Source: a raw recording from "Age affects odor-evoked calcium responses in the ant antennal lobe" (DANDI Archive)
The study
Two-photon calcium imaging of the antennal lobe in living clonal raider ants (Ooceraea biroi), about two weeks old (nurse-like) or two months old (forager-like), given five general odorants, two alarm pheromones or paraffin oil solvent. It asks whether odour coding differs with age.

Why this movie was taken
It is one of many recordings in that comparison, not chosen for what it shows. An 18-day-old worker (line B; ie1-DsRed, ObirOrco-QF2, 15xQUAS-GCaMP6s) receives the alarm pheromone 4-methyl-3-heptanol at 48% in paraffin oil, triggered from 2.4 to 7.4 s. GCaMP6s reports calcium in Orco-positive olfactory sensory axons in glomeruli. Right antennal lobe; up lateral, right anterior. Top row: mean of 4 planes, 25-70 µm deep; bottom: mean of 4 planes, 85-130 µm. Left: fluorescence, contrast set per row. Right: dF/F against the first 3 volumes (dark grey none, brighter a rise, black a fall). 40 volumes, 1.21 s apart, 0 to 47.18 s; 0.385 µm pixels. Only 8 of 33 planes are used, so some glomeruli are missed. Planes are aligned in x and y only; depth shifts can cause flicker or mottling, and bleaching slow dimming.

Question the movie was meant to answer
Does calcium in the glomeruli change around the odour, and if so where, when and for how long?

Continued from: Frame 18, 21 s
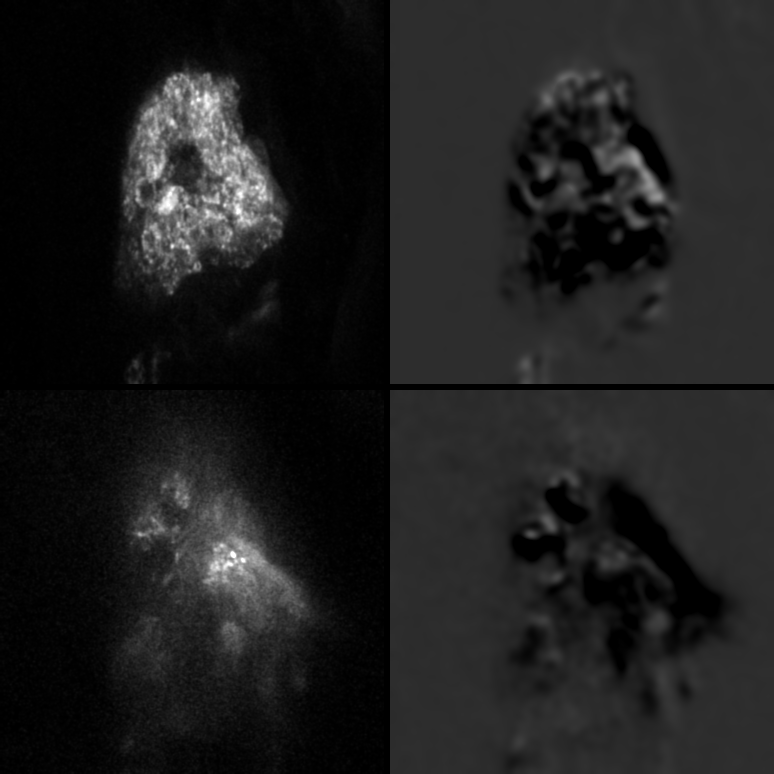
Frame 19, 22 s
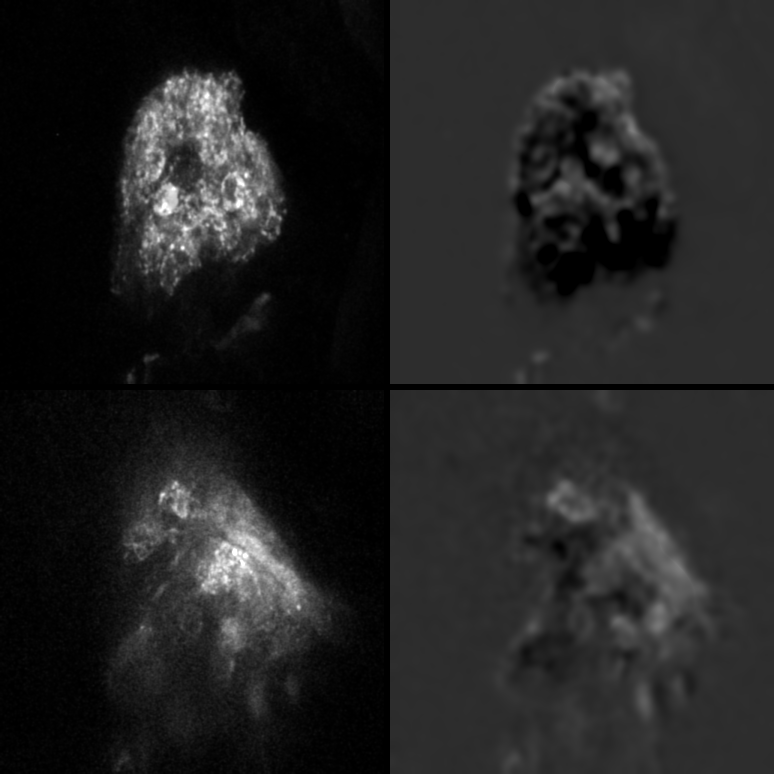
The antennal lobe has moved back towards its usual position almost 15 seconds after the valve closed, so the sensory terminals that seemed to fall silent at 21 s had mainly been displaced. The superficial ring-shaped glomerulus returns as the ring-like profile posterior to the landmark disappears. Deeper, the fibre band recovers its sharp outer edge and goes from a deep fall to a rise within one volume. Axons could resume firing that quickly, but that would not swap one glomerular profile for another.

The former candidate glomerulus is elevated again, now mostly around its rim, while its neighbour sits near baseline. That difference could be glomerulus-specific, but its return with the band again favours position over calcium. The round responding glomerulus at the band's medial end has persisted through both positions and is still a little over a quarter above its pre-odour contrast, slightly less than at 18 s, as if its calcium is beginning to fall. The patch posterior to it is raised only weakly. The superficial medial fall still follows the retracted edge.

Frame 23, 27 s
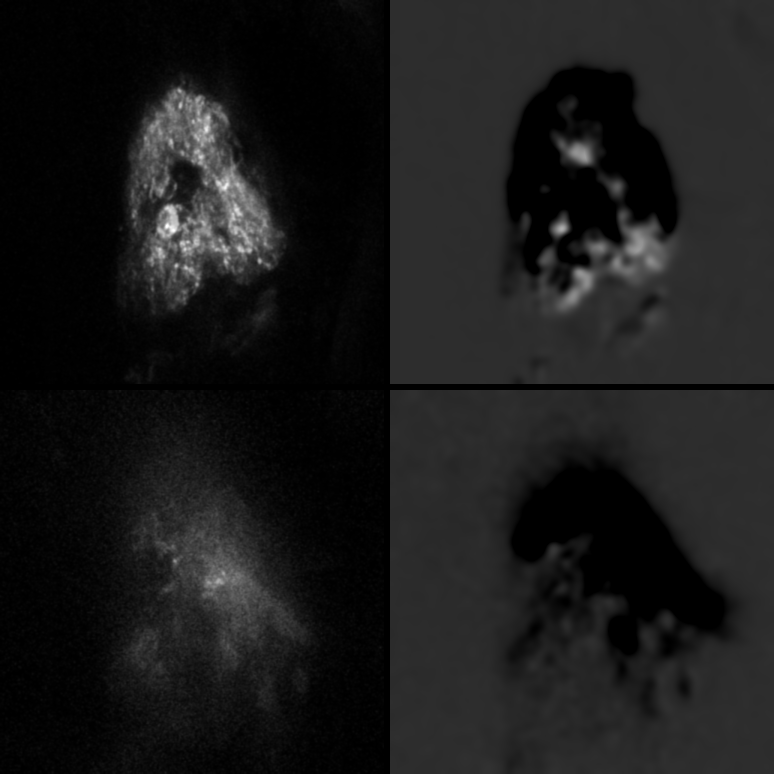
The antennal lobe holds nearly still for three volumes, then undergoes its most extensive displacement so far, about 19 s after the valve closed. While it is still, the former candidate glomerulus dims at 23 s and recovers at 24 to 25 s within the same outline, and the fibre band does the same. This again favours small depth shifts or shared fluctuation over calcium specific to one receptor channel.

At 27 s the superficial lobe loses its lateral cap and anterior shoulder, while its landmark glomerulus and unlabelled core slide medially and the ring-shaped glomerulus disappears. The compact rise by the core marks labelled neuropil filling the core's former place, and the medial edge rises as tissue moves into it. Deeper, both lateral glomeruli and most of the fibre band fade into haze. Mass silencing of sensory axons could dim them, but would not move the landmarks; photobleaching would be gradual. A tilt or depth shift with the medial slide is more likely, probably from body or brain movement.

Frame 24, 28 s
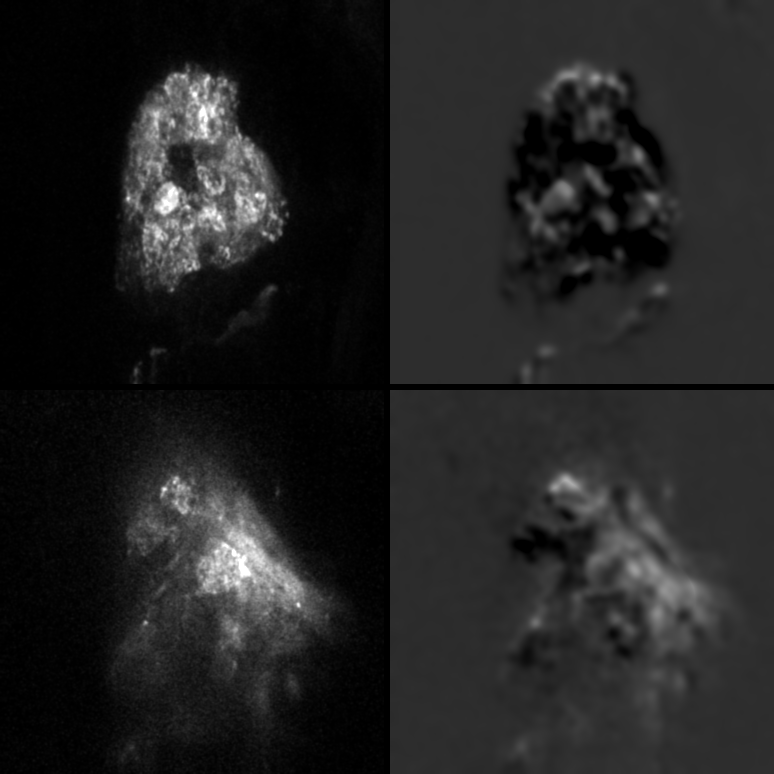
The antennal lobe has rebounded within one volume, about 21 s after the valve closed, so the sensory axons that seemed silenced at 27 s had mainly moved out of the sampled planes. Superficially, the landmark glomerulus and unlabelled core slide back laterally together and the lateral cap reappears. Deeper, both lateral glomeruli and the fibre band return, along with the large speckled profile, probably a glomerulus, that has sat against the band's inner side since the start.

The return is not to quite the usual depth or tilt. The superficial ring-shaped glomerulus is still missing, and a smaller ring-like profile sits beside the core instead, just as after the first displacement at 2 s. The landmark sits in a dF/F rise, but its neighbours form a mosaic of rises and falls, so this is not secure activation. The former candidate glomerulus rises mostly along its lateral edge while its neighbour falls, which fits a displaced outline better than calcium filling its terminals. The responding glomerulus at the band's medial end merges into a broad band rise, so its outline cannot be followed here. Its site is still about 30% brighter against its surroundings than before odour, so the response has probably not ended.

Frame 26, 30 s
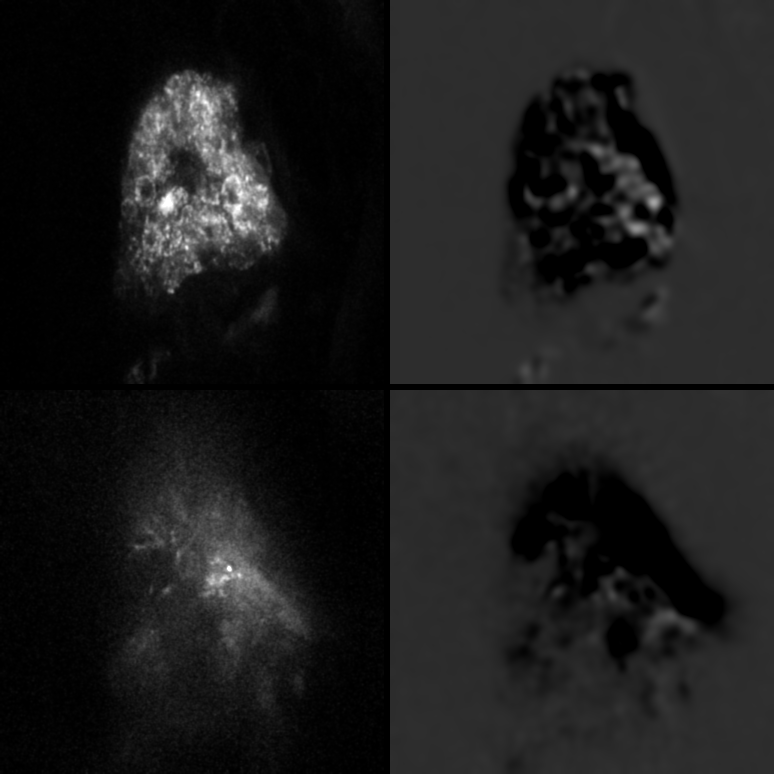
The antennal lobe finishes returning to its usual position and then shifts abruptly again, almost 23 s after the valve closed, so the near-total deep fall is probably lost sampling rather than silenced sensory axons. At 29 s the superficial ring-shaped glomerulus is back, the medial fall spreads again and the fibre band's outer edge firms up. The former candidate glomerulus dims only slightly, so these changes follow position. The responding glomerulus at the band's medial end is now weaker, about a quarter above its pre-odour contrast.

By 30 s both lateral deep glomeruli have lost their outlines, and the band's outer margin has faded. The large speckled glomerulus shrinks to a small bright patch, as if only its edge were still sampled. The superficial anterior-lateral shoulder draws inward while the landmark and core stay nearly in place, which resembles 17 s more than the medial slide at 27 s.

These displacements recur before odour and long after it, so they probably reflect ongoing movement, perhaps gut or muscle contractions. The patchy anterior rises lie among reshaped profiles and do not show a secure calcium response.

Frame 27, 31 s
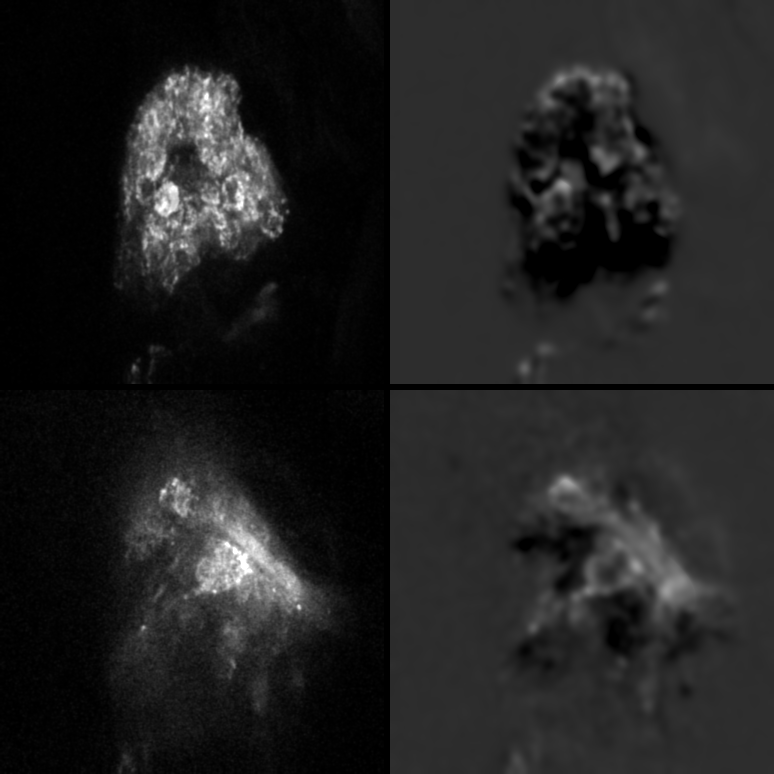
The antennal lobe has rebounded within one volume, almost 24 s after the valve closed, so the deep sensory axons apparently silenced at 30 s had mainly left the sampled planes. The more lateral deep glomerulus and the fibre band reappear, and the large speckled glomerulus expands from a small patch to a full profile against the band's inner side. Synchronous firing could brighten terminals, but would not restore whole outlines.

As at 28 s, the lobe has probably not regained its starting depth or tilt. The speckled glomerulus rises mainly around its rim while its centre stays near baseline, as expected if a wider cross-section is now sampled rather than calcium filling its terminals. The former candidate again rises mostly along its lateral edge, and its neighbour remains faint and below baseline. Superficially, the landmark glomerulus becomes a larger, complete oval, but only part of it rises, while the medial margin still falls broadly. No new glomerulus shows a secure response. The earlier round response at the band's medial end is no longer distinct and only slightly above its pre-odour contrast, consistent with its calcium decaying, although the imperfect position could also weaken it.

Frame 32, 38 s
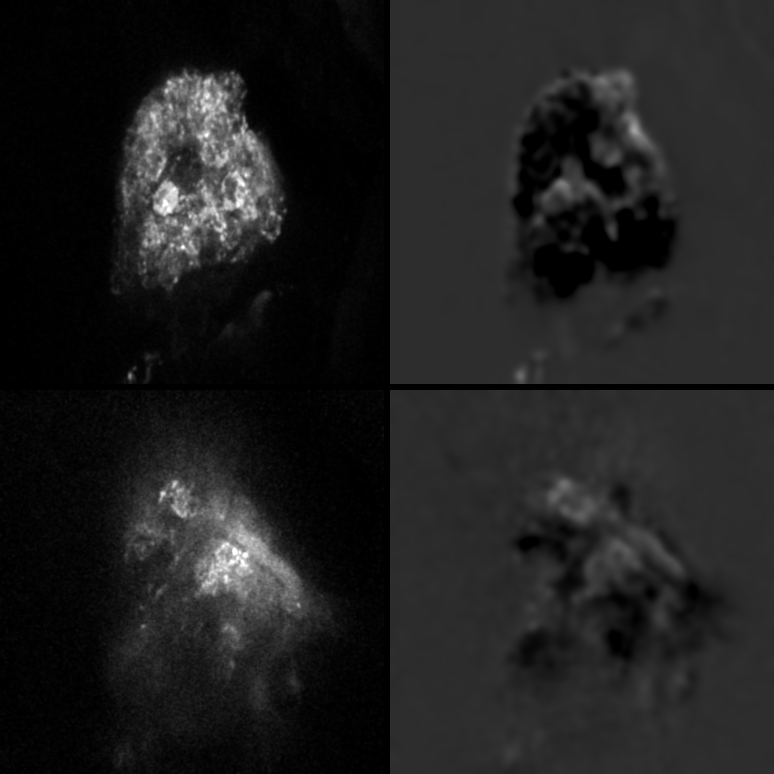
The antennal lobe makes only small movements over these six seconds, 24 to 30 s after the valve closed, and no new sensory response appears. The round response at the medial end of the fibre band is reduced to a faint remnant, varying between about 13 and 31% above its pre-odour contrast as the lobe jitters, which suggests a slowly fading calcium tail. The superficial lobe keeps its outline, landmark and ring-shaped glomerulus throughout. Deeper, the former candidate glomerulus and fibre band fall together at 33 s, rise at 34 s, fall at 35 s and rise again at 36 s. By 38 s the candidate is still modestly elevated, while the band has an inner rise and an outer fall.

Shared bursts of firing could make axons and terminals fluctuate together, but that paired edge fits a small depth or sideways shift better. The near-alternation may be a brain movement, such as pumping or muscle contraction, sampled too slowly to show its true rhythm.

The neighbouring glomerulus stays below baseline while its faint outline becomes somewhat clearer, and the superficial medial fall persists. A lasting change in depth or tilt probably explains both, although bleaching may contribute.

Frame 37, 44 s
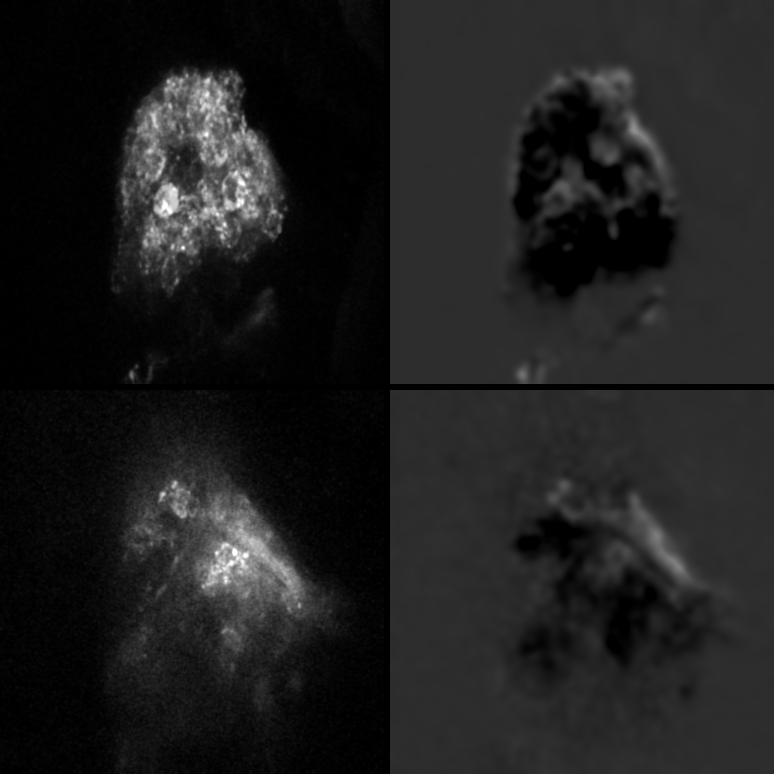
The antennal lobe stays close to one position from 31 to 36 s after the valve closed. Its sensory terminals show no new response, and the round response at the fibre band's medial end has faded to only about a tenth above its pre-odour contrast, without a distinct outline. Because this happens while the lobe is steady, decaying calcium is a better explanation than movement. A slow drift now adds to the quick jitter. The fibre band's outer edge rises at 39 s, weakens at 40 s, rises at 41 s, nearly loses that rise at 42 s and regains it at 44 s, which again fits small edge movements sampled too slowly.

The former candidate glomerulus no longer follows the band fully: its rim-like rise lasts through 41 s, fades at 42 s and stays weak at 44 s while the band recovers. Decaying calcium could do this, but the large speckled glomerulus also loses much of its rise and the neighbouring glomerulus stays low, so a shared cause is likelier.

Superficially, the medial fall becomes more continuous while the anterior-lateral rim stays raised. Bleaching may contribute to the fall but cannot explain the rise, so slow tilt or depth drift is probably involved.

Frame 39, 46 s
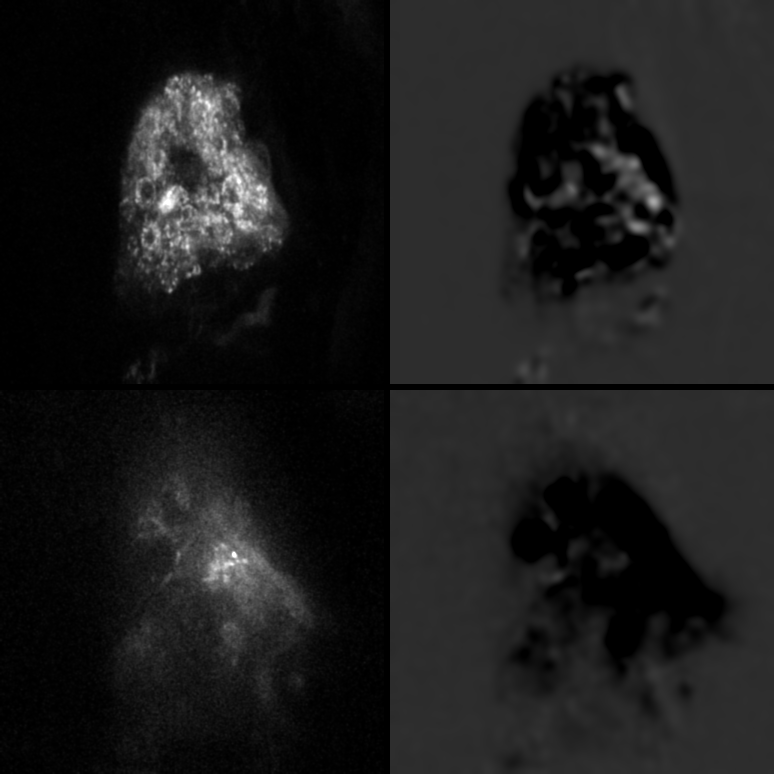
The antennal lobe holds its position for one more volume, then shifts abruptly almost 39 s after the valve closed, so the near-total deep fall is again probably lost sampling rather than silenced sensory axons. At 45 s the former candidate glomerulus and the fibre band both strengthen slightly within unchanged outlines, continuing their shared jitter.

By 46 s the candidate has faded to a remnant, the band has lost its sharp outer edge, and the speckled glomerulus has shrunk to a small bright patch, much as at 30 s. Superficially, the anterior-lateral shoulder draws inward and the landmark shows a smaller cross-section, while small ring-like profiles appear posterior and medial to it. The landmark and core barely move sideways, so depth or tilt has probably changed.

The patchy anterior rises lie among these exchanged profiles. Spontaneous activity could contribute, but so late and with the anatomy changed, they are not evidence of an odour response.

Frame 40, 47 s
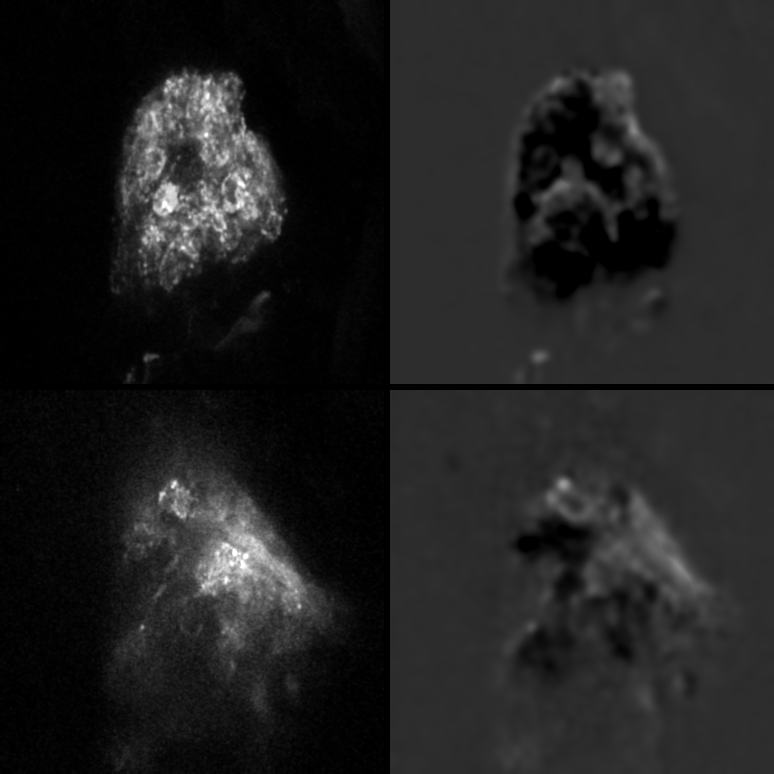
The antennal lobe rebounds within one volume, almost 40 s after the valve closed, so the deep sensory axons had mainly left the sampled planes at 46 s rather than fallen silent. The former candidate glomerulus, the sharp-edged fibre band and the full speckled glomerulus return together, while superficially the landmark regains its oval profile and the small ring-like profiles posterior and medial to it disappear. Renewed firing could brighten axons, but would not exchange these outlines.

The candidate rises around its rim but not at its centre, its neighbour stays faint and low, and the superficial medial fall persists, consistent with a lasting change in depth or tilt, perhaps with some bleaching. The site of the round response at the band's medial end stays close to its pre-odour contrast.

Over the whole recording, that one deep glomerulus shows the only convincing change tied to the odour: it brightens between 6 and 8 s, stays high to about 25 s and fades over the next 15 s. The former candidate never clearly rose during delivery, because it was just as bright at 0 s. Smaller or brief responses elsewhere could still be hidden by movement, the biased baseline or unsampled planes.

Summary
Orco-positive sensory axons enter the antennal lobe and end in glomeruli, where odour-evoked spikes should admit calcium and brighten GCaMP6s in place. One deep glomerulus, at the medial end of the fibre band, does this. It is dim through 6 s, brighter at 8 s, faintly outlined by 12 s, and fades between about 25 and 40 s. Elsewhere the lobe keeps a stable arrangement: a densely packed superficial part with a bright landmark glomerulus beside an unlabelled core, and deeper, a fibre band with a few separate glomeruli. The largest changes are movements of this tissue. The lobe was displaced before odour at 1 s, near valve closure at 7 s, and again at about 10 to 11, 17, 21, 27, 30 and 46 s, usually rebounding within one or two volumes. Whole outlines vanished and returned, so calcium alone cannot explain these. Some episodes included a medial slide of 5 to 8 µm (1, 7, 11, 27 s); others looked like depth changes (17, 30, 46 s).

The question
Yes, probably in one sampled glomerulus. The round profile at the band's medial end gained about 20% in local contrast by 8 s and 30 to 40% from 12 to 19 s, when the lobe was back in its pre-odour position. It stayed raised through several shifts and was about 10% above its starting level by 39 to 45 s. Onset lies between 6 and 8 s, since the 7 s volume was displaced. In another trial of this ant with the same pheromone, a round glomerulus in the same place also rose at about 7 to 9 s; with propionic acid it did not. The more lateral deep glomerulus is not a good candidate: during odour it was no brighter than at 0 s. Falls at 7, 17, 30 and 46 s are mainly lost sampling. Movement, the biased baseline and unsampled planes could hide other responses.

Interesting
The response began near valve closure and outlasted it by over 15 s, longer than GCaMP6s decay alone should allow. Odour may arrive late and linger, or these neurons may keep firing. I am fairly confident of the rise, less of its cause. Measuring odour at the antenna and varying pulse length would separate these.

A patch just posterior to the responding glomerulus rose in the other pheromone trial, but here was already bright before odour and showed no clear local gain. It might be a second responsive glomerulus, perhaps still active from earlier stimulation; confidence is low. Longer rests between trials and full-stack, depth-corrected imaging would test this.

The displacements recurred every 3 to 6 s until 30 s, then none so large came until 46 s. They began before odour and also occurred with propionic acid, so they are not specific to alarm. Gut, muscle or haemolymph pumping may cause them; body video with faster imaging and a calcium-independent label would show which.

